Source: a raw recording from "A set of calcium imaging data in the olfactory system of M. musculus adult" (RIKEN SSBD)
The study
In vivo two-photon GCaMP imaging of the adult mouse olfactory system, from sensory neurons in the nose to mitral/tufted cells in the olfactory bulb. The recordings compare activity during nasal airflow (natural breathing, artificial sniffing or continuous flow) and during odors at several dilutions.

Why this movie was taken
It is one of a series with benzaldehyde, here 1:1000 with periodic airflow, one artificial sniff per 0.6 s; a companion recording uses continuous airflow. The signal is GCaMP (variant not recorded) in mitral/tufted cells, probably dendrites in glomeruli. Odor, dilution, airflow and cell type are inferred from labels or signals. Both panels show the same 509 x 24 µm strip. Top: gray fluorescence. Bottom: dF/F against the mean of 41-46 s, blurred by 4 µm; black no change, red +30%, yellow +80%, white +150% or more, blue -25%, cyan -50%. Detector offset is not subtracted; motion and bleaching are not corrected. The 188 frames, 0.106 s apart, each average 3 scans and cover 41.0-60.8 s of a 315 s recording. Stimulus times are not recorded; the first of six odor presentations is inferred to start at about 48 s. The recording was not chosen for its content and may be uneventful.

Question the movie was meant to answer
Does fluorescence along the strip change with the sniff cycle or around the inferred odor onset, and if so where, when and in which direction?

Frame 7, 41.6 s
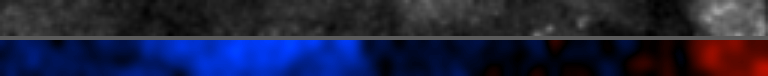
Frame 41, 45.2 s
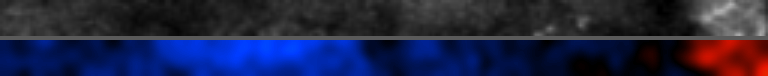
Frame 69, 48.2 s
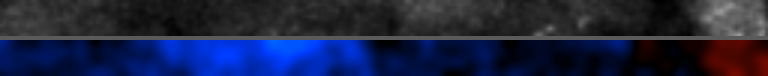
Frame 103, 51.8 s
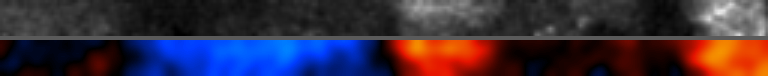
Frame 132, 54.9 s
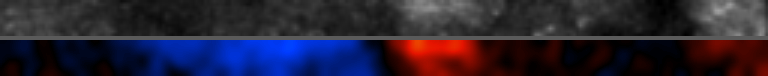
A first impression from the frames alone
Odor latency largely follows the phase each region already had in the clean-air sniff cycle. Seen: before the surge the center peaks first, the outer end follows by about 0.1 s, and the end patch is nearly opposite. The surge starts in the center at its expected sniff time, near 49.0 s. The end patch starts at about 49.3 s, half a cycle later, when its own clean-air rise was due: stepping 0.6 s from its highs at 41.6 and 45.2 s predicts highs near 49.4 and 50.0 s. It is strongly raised at 50.0, 51.2 and 51.8 s, so it keeps its phase through the odor. The region between the center and the bright spots also lags the center, by about 0.2 s in the surge. The outer end is an exception, because its lag is not resolved at surge onset. Inference: one property, such as receptor sensitivity, epithelial position or feed-forward inhibition, may set both airflow phase and odor latency. The notes report a similar surge order under continuous airflow, so sniff timing alone may not set it.

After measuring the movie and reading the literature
Airflow rhythm only loosely predicts odor response order
In one strip of a mouse olfactory bulb, six patches each kept a steady timing to clean-air sniffs, but that timing did not reliably predict the order in which they responded to one odor pulse, and the patch that seemed to fit best gave no prompt response when airflow was continuous.

The general claim was tested on six patches in one strip and one odor presentation, and is not supported. The needed tests, six presentations, several dilutions and many glomeruli, cannot be run on these files, and there is no circuit manipulation.

During clean-air sniffs the patches have stable phases. The middle lags the center by 0.08 s (11 of 12 cycles), the outer end by 0.12 s (12 of 12), and the end patch is nearly opposite (12 of 12). The rhythm is nearly absent in continuous airflow, so sniff pulses drive it.

At the first odor surge the center leads, bright-spot patch and outer end follow by about 0.1 s, and middle, patch 590-640 and end patch by about 0.3 s. The first reader's times are largely right, and 5 of 5 odor-period peaks of the end patch fall within 0.06 s of its clean-air timing.

But middle and outer end swap order, and patch 590-640 shares the center's phase yet rises late. Rank correlation across six patches is 0.23 to 0.60 by definition (p 0.12 to 0.33), and 0.80 (p 0.17) for the four strongly modulated ones. A moderate link remains possible.

The continuous-airflow companion separates two things. The five excited patches nearly keep their order (rho 0.90), so sniff pulses are not needed for it. The end patch does not: it dips 8% as neighbors surge, lower than in 0 of 135 overlapping control windows matched, and rises slowly as they recover. With sniffs it also dips at surge onset, outside the range of all pre-odor residuals, and an early sniff fits this poorly.

My reading is patch-specific odor latency in five patches, and suppression followed by release in one. Seen are the timings and dips; inhibition is untested. Against it, the end patch's odor response is mainly a raised mean (+0.5), with its cycle only 1.6-1.9 times larger, so delayed excitation or rebound is also needed, and smaller slow rises occur later without a surge.

Averaging three scans gives 0.106 s per frame, so lags near 0.1 s are interpolated. Fast GCaMP kinetics differences, display clipping at the first peak, and scattered light at columns 505-640 may bias small lags. None readily creates the opposite phase or the 0.3 s lags. The excerpt holds only the first presentation.

The nearest paper opened, PMC7378796, links baseline sniff phase and odor timing by cell type; PMC6397951 shows glomerulus-specific latency; PMC6597857 shows suppression shared by air and odor. Only the one end patch's behavior is left as possibly new, and the probable source paper, unreadable here, may show it.

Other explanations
1. One property (receptor sensitivity, epithelial position, feed-forward inhibition) sets both phase and latency: about 15%. For: center first in both, outer-end lag about 0.12 s in both, end patch last in both, four strong patches rho 0.80. Against: outer/middle reversal, patch 590-640, six-patch rho 0.23-0.60, none significant. Six patches cannot exclude a moderate link.
2. Delayed direct odor excitation of the end patch added to its airflow rhythm: about 20%. For: pedestal of 0.5 against a 1.6-1.9-fold cycle increase. Against: onset dip, and no prompt excitation in continuous airflow.
3. Mitral/tufted mixture sets phase: about 7%. Untestable here, cell type not resolved.
4. Scattered light from neighbors gives the weak phases at 505-640. Plausible; removing these two patches leaves four, with outer and middle still reversed.
5. Motion, focus, averaging or display artefact: under 5%.

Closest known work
Nearest opened: PMC7378796. M/T cells are sniff-locked, also in GCaMP6f; baseline sniff phase classifies putative mitral and tufted cells; odor advances putative mitral firing. Same: baseline phase related to odor timing. Different: cell-type level, no patch-by-patch phase against latency.
PMC6397951 (opened): onset latency of juxtaglomerular cells is glomerulus-specific across about 150 ms. Same: latency identity. Different: interneurons; no airflow-phase test in passages read.
PMC6597857 (opened): latency diversity under artificial inhalation, and suppression that can be the same in clean air and odor; clean-air responses too rare to compare latencies.
PMC3432043 (opened): respiration-linked membrane oscillations in rat M/T cells, influenced by odor.
PMC3610170 (opened): M/T odor responses predicted from sniff-triggered averages.
PMC10957668 (opened): review, mitral and tufted cells fire at different respiratory phases.
Abstracts only: PMC3027679, PMC5179112, PMC13116878, PMC12506969.
Left as new: only the single end patch keeping clean-air timing through odor, with an onset dip, and losing its prompt response in continuous airflow.

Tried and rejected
Phase-latency rank correlation over six, five and four patches, with peak and half-rise phases, raw and subtracted latencies: none significant. Adjacent columns were not used as samples because they are not independent. An early sniff as the cause of the end-patch dip: poor fit. Gain alone for the end patch: rejected by the pedestal. My earlier statement of three- to fivefold higher peaks was misleading as evidence for gain and is withdrawn. Motion: rejected. One onset script failed on an index error and was redone. The end-patch half-rise in continuous airflow was discarded (peak only 0.05). Ten literature searches found no plot of clean-air phase against odor latency by glomerulus.

